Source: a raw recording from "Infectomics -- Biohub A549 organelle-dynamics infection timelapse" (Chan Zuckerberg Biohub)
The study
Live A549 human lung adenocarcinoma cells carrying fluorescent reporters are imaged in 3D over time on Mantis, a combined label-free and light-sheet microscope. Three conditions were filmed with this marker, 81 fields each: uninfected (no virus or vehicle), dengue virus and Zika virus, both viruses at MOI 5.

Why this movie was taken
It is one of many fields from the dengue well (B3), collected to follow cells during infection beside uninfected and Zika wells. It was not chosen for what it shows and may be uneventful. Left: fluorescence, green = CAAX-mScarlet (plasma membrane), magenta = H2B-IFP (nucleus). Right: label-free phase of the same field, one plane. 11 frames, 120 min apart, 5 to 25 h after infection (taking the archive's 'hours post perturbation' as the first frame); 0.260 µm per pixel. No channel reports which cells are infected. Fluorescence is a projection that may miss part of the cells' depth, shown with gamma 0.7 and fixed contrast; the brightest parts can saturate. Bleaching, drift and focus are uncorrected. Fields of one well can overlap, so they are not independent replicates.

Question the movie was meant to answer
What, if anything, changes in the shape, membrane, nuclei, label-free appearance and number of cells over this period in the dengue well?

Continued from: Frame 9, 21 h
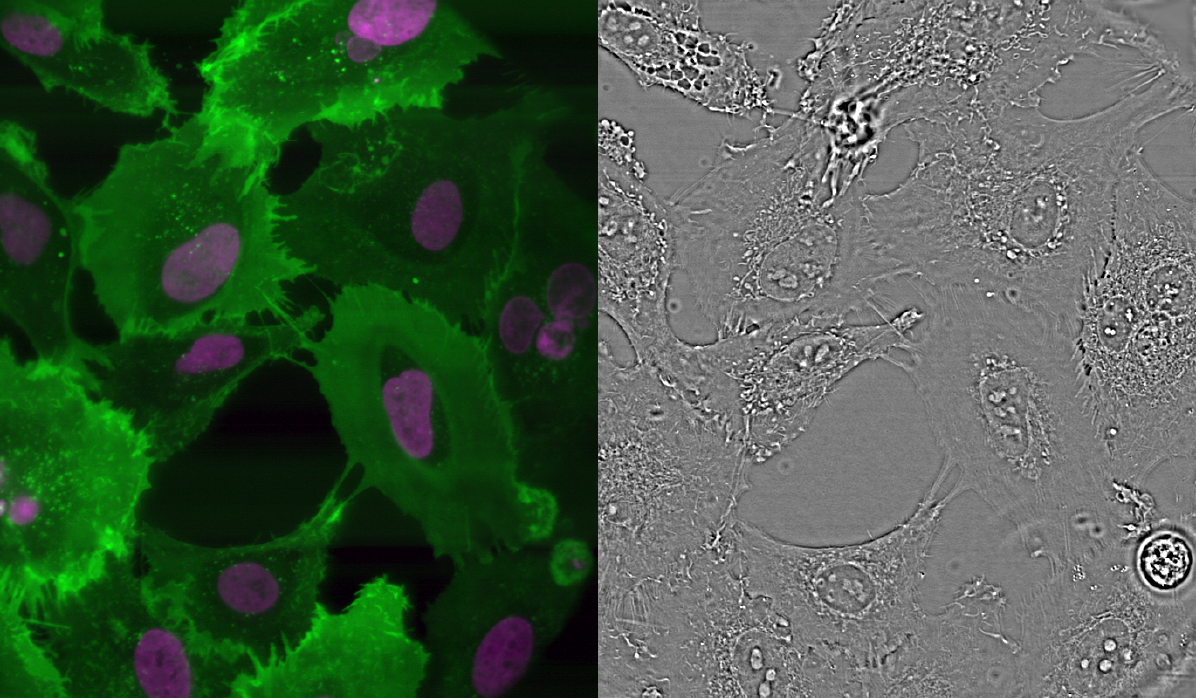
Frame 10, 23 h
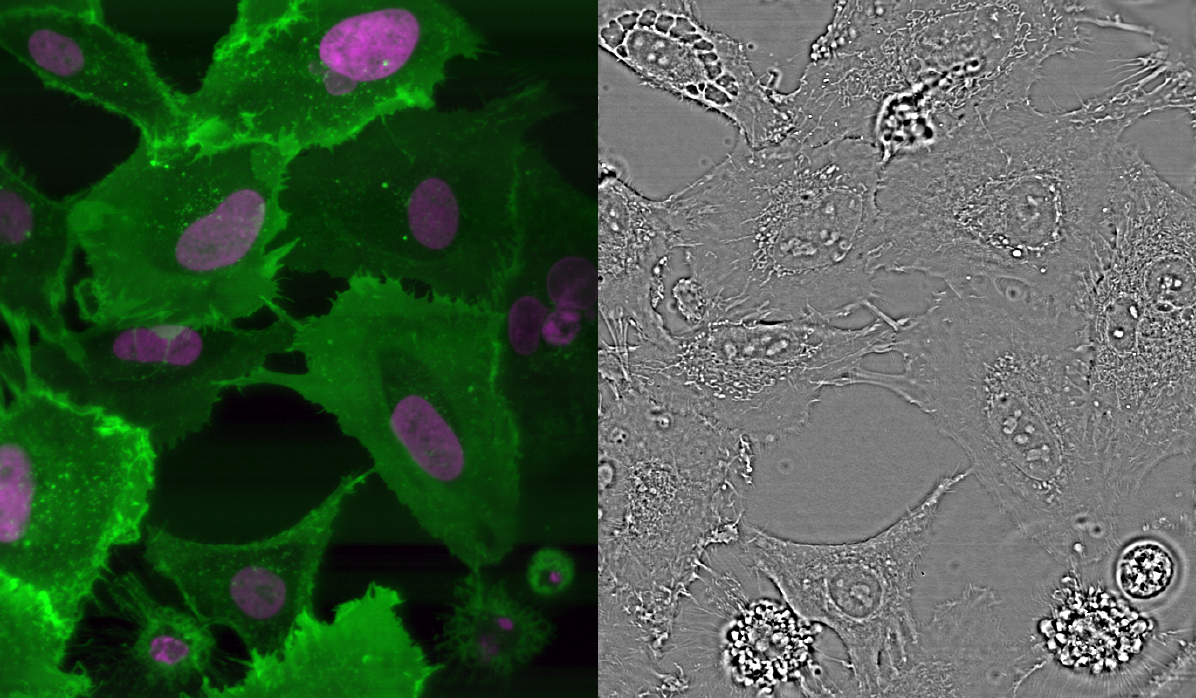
Two more cells, both along the bottom of the field, have probably entered apoptosis within this interval. At 21 h each was spread around a large, smooth nucleus; now each is a refractile mass of blebs with a small, condensed H2B remnant and a halo of CAAX-lined retraction fibres, as expected when caspase-driven contraction collapses a cell that is still anchored. Neither shows a chromosome plate, so mitosis fits poorly. One collapses beside the earlier lower-right sphere and the other about 90 µm away, so with the cell at the top this makes four probable deaths scattered through the field. That timing would suit a late effect of dengue, but uninfected A549 cells on the same instrument also bleb and die, and light stress or chance remain possible without an infection marker.

The upper-left cell's foam has become fewer, larger vacuoles packed around its nucleus, probably through fusion or swelling, yet it stays spread. The remaining cells keep migrating. The small central cell's nucleus has elongated beneath sharp CAAX lines, probably a neighbour's overlapping edge or nuclear folds. The left cell's large nucleus has now entered view, so the 21 h bodies were not its whole chromatin.

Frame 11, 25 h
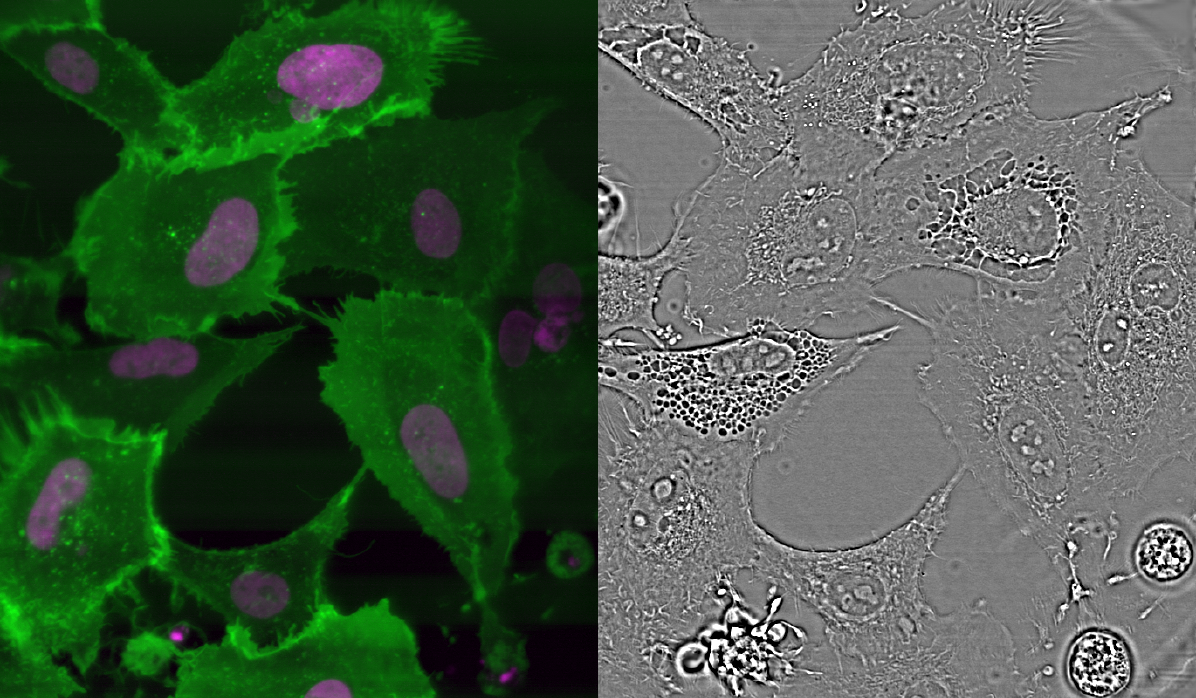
Vacuolation has appeared in two more cells. By phase, the small central cell's cytoplasm is now packed with round vacuoles, the well-separated ones about 1.5 to 2 µm across, and the large flat cell to its upper right has a collar of them around its nucleus; both were merely granular at 23 h. CAAX does not clearly outline the vacuoles, so swollen ER or late endosomes may fit better than macropinosomes. Both cells keep smooth nuclei and stay spread, while the upper-left cell has lost much of its vacuolation, so the swelling looks partly reversible and need not lead to death. In other work, Zika virus makes large ER-derived vacuoles (PMC6971992) and dengue alters unfolded-protein-response proteins in A549 cells by 28 h (PMC3966871), but dengue involvement here remains a guess.

The dying cells are progressing: one has rounded into a granular sphere, the other has swollen blisters and a bright, condensed H2B remnant. The corpse at the top has shrunk to a small patch over its neighbour. At the left edge a spread cell has pulled away, leaving bare substrate, retraction fibres and a refractile body, so it is probably dying too.

The left cell's ruffled front has become a smooth, taut edge. The lines over the small central cell's nucleus vanished as its neighbour withdrew, favouring overlap. The right-hand H2B cluster persists.

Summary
These A549 cells crawl by extending ruffled, CAAX-rich lamellae, gripping the substrate and contracting their rears, probably through actomyosin. From 5 to 15 h they swapped neighbours, reversed polarity and left retraction fibres. By 15 h they had tightened around a central gap with smooth, concave edges that suggest tension. Several nuclei bent, notched and reopened while remaining intact. Probable apoptosis began at 17 h, when a cell at the top blebbed, lost its nucleus and then shrivelled; the larger nucleus seen there later belongs to a neighbour. A second cell collapsed at the lower right by 19 h and became a compact sphere by 21 h. Two more along the bottom collapsed by 23 h, and a cell at the left edge had probably followed by 25 h. Vacuoles filled the upper-left cell at 21 h and two more cells at 25 h. Other cells stayed spread and motile, so late damage was patchy.

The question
The movie answers this partly. It shows what changed but not whether dengue caused it. Shape changed throughout through migration, and membrane signal followed ruffles, contacts and retraction fibres without a sustained trend. Most nuclei stayed smooth or reversibly deformed; H2B was lost or condensed in dying cells (17 to 25 h). Elsewhere H2B dimmed to about half, as it did in the uninfected fields, so that is fading. The clearest label-free changes were late: vacuolation (21, 23 and 25 h) and refractile dying cells (17 to 25 h). At least four cells probably died and no division was clearly seen; about 10 to 13 nuclei were in view throughout, but cells crossing the edges prevent a reliable count. Two uninfected fields showed no cells packed with such vacuoles, whereas another dengue field did at 25 h and a Zika field had one vacuolated cell at 23 h. Deaths are less telling: one uninfected field had them at 7, 11 and 25 h. So vacuolation is the better candidate for a viral effect, but a few fields without an infection marker cannot establish it.

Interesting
1. Three cells vacuolated late while keeping intact nuclei, and one partly recovered. The absence of CAAX outlines suggests swollen ER or late endosomes; Zika is known to make ER-derived vacuoles (PMC6971992). I am confident of the vacuoles, unsure of their origin and of any viral link. ER and LAMP1 reporters, a dextran uptake assay and dengue NS3 or envelope staining would test this, with vacuolation scored blind across conditions.

2. The right-hand cell held two nuclei with nucleoli and a lumpy H2B ring that lasted 20 h. From 7 h on the ring stayed about twice as bright as those nuclei, so it was not visibly digested. An abnormal extra nucleus now seems likelier than engulfed chromatin, but its identity is open. Lamin, LAMP1 and cGAS staining in 3D would separate these.

3. No mitosis was clearly caught here over 20 h, although another dengue field shows anaphase at 7 h and condensed chromosomes at 11 h, so the well as a whole was not arrested early. In other work dengue lowers cell-cycle proteins in A549 cells by 28 h (PMC3966871), so a later slowing is possible; few cells, two-hour sampling, phototoxicity and chance make this weak. Faster imaging with a cell-cycle reporter, a caspase-3 reporter and unilluminated controls, counted across wells, would test it.

